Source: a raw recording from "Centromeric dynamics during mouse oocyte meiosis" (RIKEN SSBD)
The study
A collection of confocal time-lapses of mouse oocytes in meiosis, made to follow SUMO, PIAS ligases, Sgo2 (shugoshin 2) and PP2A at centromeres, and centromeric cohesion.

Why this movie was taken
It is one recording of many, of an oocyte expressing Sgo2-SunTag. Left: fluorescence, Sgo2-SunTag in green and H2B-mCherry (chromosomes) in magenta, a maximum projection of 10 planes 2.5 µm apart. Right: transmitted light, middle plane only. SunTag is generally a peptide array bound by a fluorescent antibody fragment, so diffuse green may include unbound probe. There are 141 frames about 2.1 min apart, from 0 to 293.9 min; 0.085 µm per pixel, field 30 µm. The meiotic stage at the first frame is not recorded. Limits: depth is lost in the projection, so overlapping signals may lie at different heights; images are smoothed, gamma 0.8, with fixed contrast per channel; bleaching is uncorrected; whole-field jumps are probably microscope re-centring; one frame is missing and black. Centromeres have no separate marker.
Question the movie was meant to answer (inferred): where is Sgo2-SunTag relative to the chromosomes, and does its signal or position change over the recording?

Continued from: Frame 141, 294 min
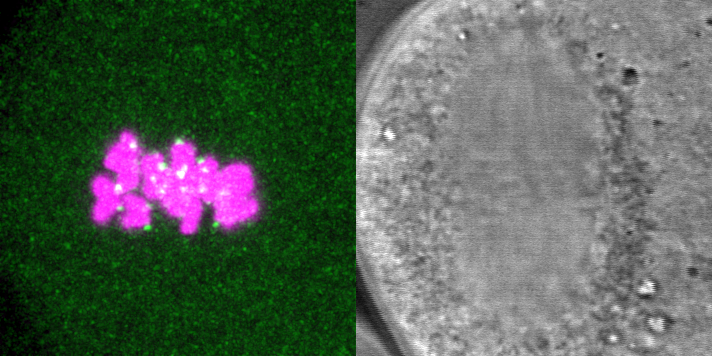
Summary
Mouse oocytes part homologous chromosomes at meiosis I while keeping sister chromatids joined; in other work, Sgo2-PP2A protects centromeric cohesin for this. This oocyte began with about 20 condensed chromosomes, probably bivalents at metaphase I, many carrying Sgo2 foci. They stayed together until about 31 min. Foci dimmed as chromosomes slimmed at 34 min, homologs separated from about 36 min, and two sets lay about 10 µm apart by 40 min and 18 by 44, with foci essentially gone. The set that stayed in view packed into one mass by 86 min, in what is probably the first polar body. Sgo2 foci returned there from 111 min, and from 130 min its chromosomes scattered without forming a plate. The oocyte's own set, largely out of view from 48 to 197 min, reappeared with bright Sgo2 foci by 231 min. It loosened, then formed a bar across a probable meiosis II spindle by 260–265 min. Its end chromosomes kept straying and returning until 294 min, without anaphase II. Throughout, spindles, centromeres and cytokinesis were inferred, not labelled.

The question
The movie answers this partly. Sgo2-SunTag sits in compact chromosomal foci, probably centromeres (0 min), weakens from 34 min, is essentially gone by 38–40 min and is undetectable on both visible sets at 44 min. Sharp chromosomes, steady diffuse signal and a still-visible off-chromosome speck make real loss likelier than a focus effect; two sister recordings (L8, L14) also lose their foci as anaphase begins, and endogenous Sgo2 is reported to be displaced at meiosis I exit and recruited again toward metaphase II (PMC12436617). In the probable polar body foci return from 111 min, reach about two-thirds of their starting brightness at 124–136 min, then fade. On the oocyte's set they are bright at 231 min and remain so at 294 min, about as bright as at the start. When that set reloaded is unknown, because it was out of view until a bright focus appeared at 202–204 min. Centromeric identity, exact amounts, and release versus degradation remain unresolved, given sparse planes, bleaching and no centromere marker. Sgo2 presence does not itself show cohesin protection.

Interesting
1. The oocyte's chromosomes carry Sgo2 foci more than twice as bright as the probable polar body's in the same frames (231–233 min), where diffuse signal is also about three times higher; L14 shows a similar contrast. The polar body may run short of protein or probe, or recruit it weakly. Its foci had been brighter at 124–136 min, so it could load Sgo2 at first. The difference is clear, but depth and longer imaging of a small compartment may exaggerate it. Test: full-depth, sparse imaging with endogenous Sgo2, phosphorylated H2A and centromere staining.

2. The probable polar body's chromosomes move singly and never form a plate (130–248 min), yet about 17–20 bodies at 225 min argue against wholesale sister separation. Scattering also occurs in the corresponding compartments of L5 and L14. Disorganised microtubules may pull on still-paired sisters. Scattering is clear, the cause moderately likely. Test: label tubulin, kinetochores and Rec8.

3. The oocyte's end chromosomes stray and return (262–294 min), with some Sgo2 foci at pole-facing or outer edges. This could be attachment correction, with Sgo2 on centromeres under tension; plate rotation is a serious alternative, so confidence is low to moderate. Test: track kinetochores in 3D, check cold-stable attachments, and inhibit Aurora kinases.

